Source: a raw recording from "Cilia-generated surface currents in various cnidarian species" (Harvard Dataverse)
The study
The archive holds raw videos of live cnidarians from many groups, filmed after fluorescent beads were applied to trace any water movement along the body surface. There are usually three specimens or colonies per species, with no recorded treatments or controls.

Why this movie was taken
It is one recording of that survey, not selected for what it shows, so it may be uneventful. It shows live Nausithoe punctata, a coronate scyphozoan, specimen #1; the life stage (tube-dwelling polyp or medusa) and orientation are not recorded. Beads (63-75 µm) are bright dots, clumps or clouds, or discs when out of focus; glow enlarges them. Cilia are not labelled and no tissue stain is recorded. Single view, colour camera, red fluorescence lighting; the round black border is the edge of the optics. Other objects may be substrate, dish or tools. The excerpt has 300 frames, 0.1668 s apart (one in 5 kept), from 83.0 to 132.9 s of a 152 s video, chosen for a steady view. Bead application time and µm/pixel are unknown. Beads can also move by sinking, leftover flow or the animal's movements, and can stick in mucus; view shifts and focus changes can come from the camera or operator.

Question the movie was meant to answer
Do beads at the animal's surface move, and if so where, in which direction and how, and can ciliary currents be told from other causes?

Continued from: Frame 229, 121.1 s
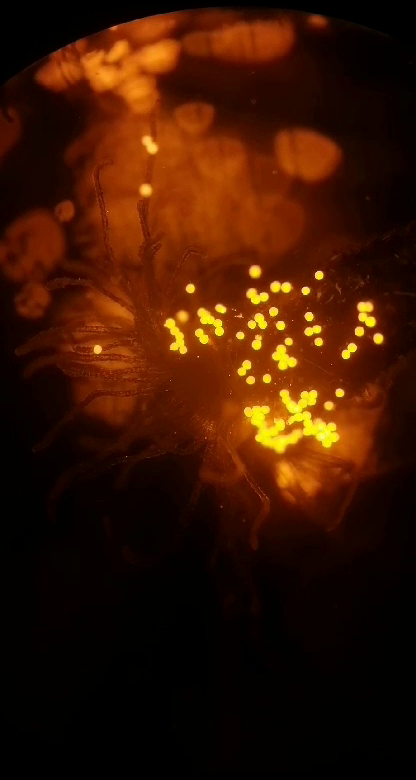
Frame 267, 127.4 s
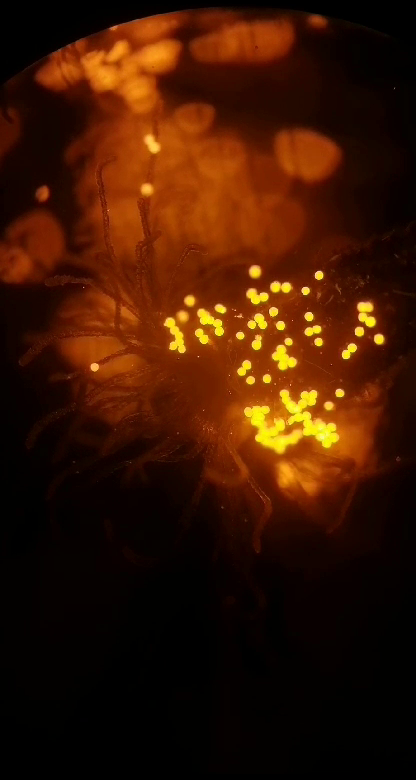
The polyp makes a second fast swing in the same crown sector. Until about 126.0 s its tentacles barely move; within roughly a third of a second they have swept away from the extended tentacle and parted over the defocused glow behind them, while a tentacle beside the extended one has bent sharply across neighbouring tentacles. By 127.4 s there is slight recoil. This repeat, about 28 s after the first, points to epithelial muscle contraction, probably nerve-triggered, though two swings don't establish a rhythm. The lone bead is thrown about two and a half widths and sits at a visible tentacle's end, so it is very probably stuck there.

The bead by the extended tentacle's base instead creeps fairly steadily toward the centre, about 1.4 widths at roughly 16 µm/s, with at most a slight extra step during the swing, although the first swing had flicked it clearly. It also blurs slightly, so it is changing depth. It has probably come loose from the moving tissue, which favours sinking, sliding mucus or a local current; one bead cannot decide between them.

The paired defocused discs keep drifting outward at roughly 35-50 µm/s. A large faint disc also crosses from behind the crown and away from it between 124.2 and 126.2 s, at about 1 mm/s, so a fast outer drift, or sinking, recurs.

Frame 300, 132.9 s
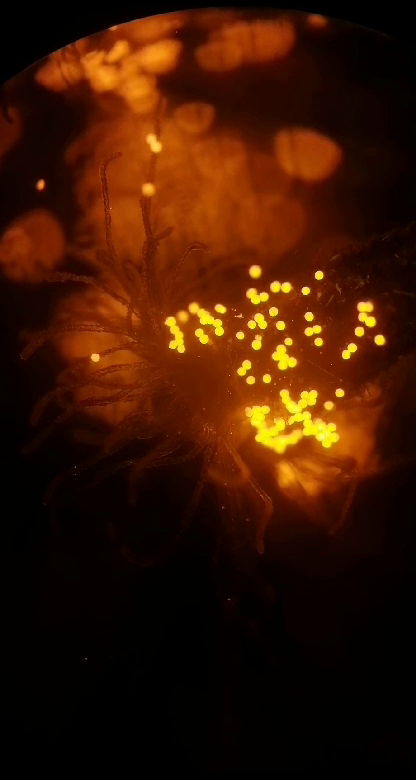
The polyp recovers from its second swing as it did from the first. The tentacle that bent across its neighbours withdraws from them by about 131 s, and others in the sector ease back toward the extended tentacle. The lone bead returns about one width with its tentacle, slowing toward the end (mean near 14 µm/s), as relaxing muscle and elastic recoil would produce.

The bead by the extended tentacle's base keeps an almost constant 16 µm/s until about 130.5 s, then drops to about 6 µm/s as its edge comes up against neighbouring beads. A tentacle relaxing would slow gradually from the start, so the neighbours probably obstruct it, and the approach itself fits sinking, sliding mucus or a weak local current. Its slight blur favours a change of depth, but a ciliary contribution is not excluded.

Of the paired discs, the sharpening one moves toward the focal plane and slows to about 13 µm/s, so the background drift is neither uniform nor constant.

Most sharp beads stay put to the end. The movie shows muscular tentacle movements and background drift, but no identifiable ciliary current; weak or mucus-blocked ciliary activity remains possible.

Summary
The animal is probably a Nausithoe polyp with an open crown of tentacles, which in such polyps bend by epithelial muscle and catch prey around a mouth. From 83 to about 98 s the crown rested, with at most slight tip movements. Between 98.4 and 98.5 s one tentacle sector swung away from the long, bead-carrying tentacle. It recovered quickly at first and then ever more slowly, easing back and spreading for the next 20 s. A second swing of the same sector came at 126.0-126.4 s, with recovery continuing to 132.9 s. Muscle contraction followed by relaxation and elastic recoil is the likely cause, because the lone bead at a tentacle end moved out and back with its tentacle. Some tentacles, including one below the crown, also lengthened slowly throughout, by about two bead widths.

The water drifted separately. Large defocused beads or clumps left the crown at about 1 mm/s at 83-85, 108 and 124-126 s, and others drifted at 35-100 µm/s in differing directions, which suggests layered circulation, perhaps with sinking. Most sharp beads stayed put throughout, but they lie mostly on a still, debris-flecked surface beside the crown. A small cluster crept away from the crown's centre to join neighbours, and one bead crept toward it.

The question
The movie answers this partly. Most sharp beads did not move (compare 83.0 and 132.9 s). The lone bead moved with muscle (98.5-102.0 and 126.0-132.9 s). Defocused beads drifted away from the crown at 83.0-84.8 s and past it at 91.5-102.0 s; residual flow or sinking is likelier than cilia. The best candidates for ciliary transport are the small cluster, creeping at about 5-10 µm/s from 84 to 98 s, and the bead by the long tentacle's base, moving centreward at about 16-20 µm/s from 119 to 130 s. The cluster twitched in both swings, so it is coupled to tissue or its mucus. The bead was flicked by the first swing but hardly by the second and blurred as it moved, so it may have come loose and sunk or slid. No ciliary current is identifiable, but absence is not shown: many still beads probably lie on tube or substrate rather than tissue, and others may be held in mucus.

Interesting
First, the same sector swung twice, about 28 s apart, while other tentacles moved little. This could mean regional nerve-net control, spontaneous or triggered by stuck beads. I am confident of the swings, but not of a rhythm or trigger. Longer recordings with and without beads, or with an anaesthetic such as magnesium chloride, would test this.

Second, the small cluster moved nearly two bead widths from 83 to 102 s to join its neighbours, and the bead by the long tentacle's base later came up against the same group. Each nearly stopped on reaching the others. The cluster's path led away from the shadowed centre, so this is not simply transport to the mouth; mucus, tissue or local cilia could be gathering particles at the tentacle bases. Confidence in the convergence is fairly high, in its cause low. Mucus staining, close-up imaging of cilia and tracking in a muscle-relaxed polyp, with dead controls, could separate these.

Third, the beads on the long tentacle remained attached for 50 s without visible transfer to the mouth. Inert beads may adhere but lack feeding cues. This is tentative; prey extract or prey-coated beads would test it.

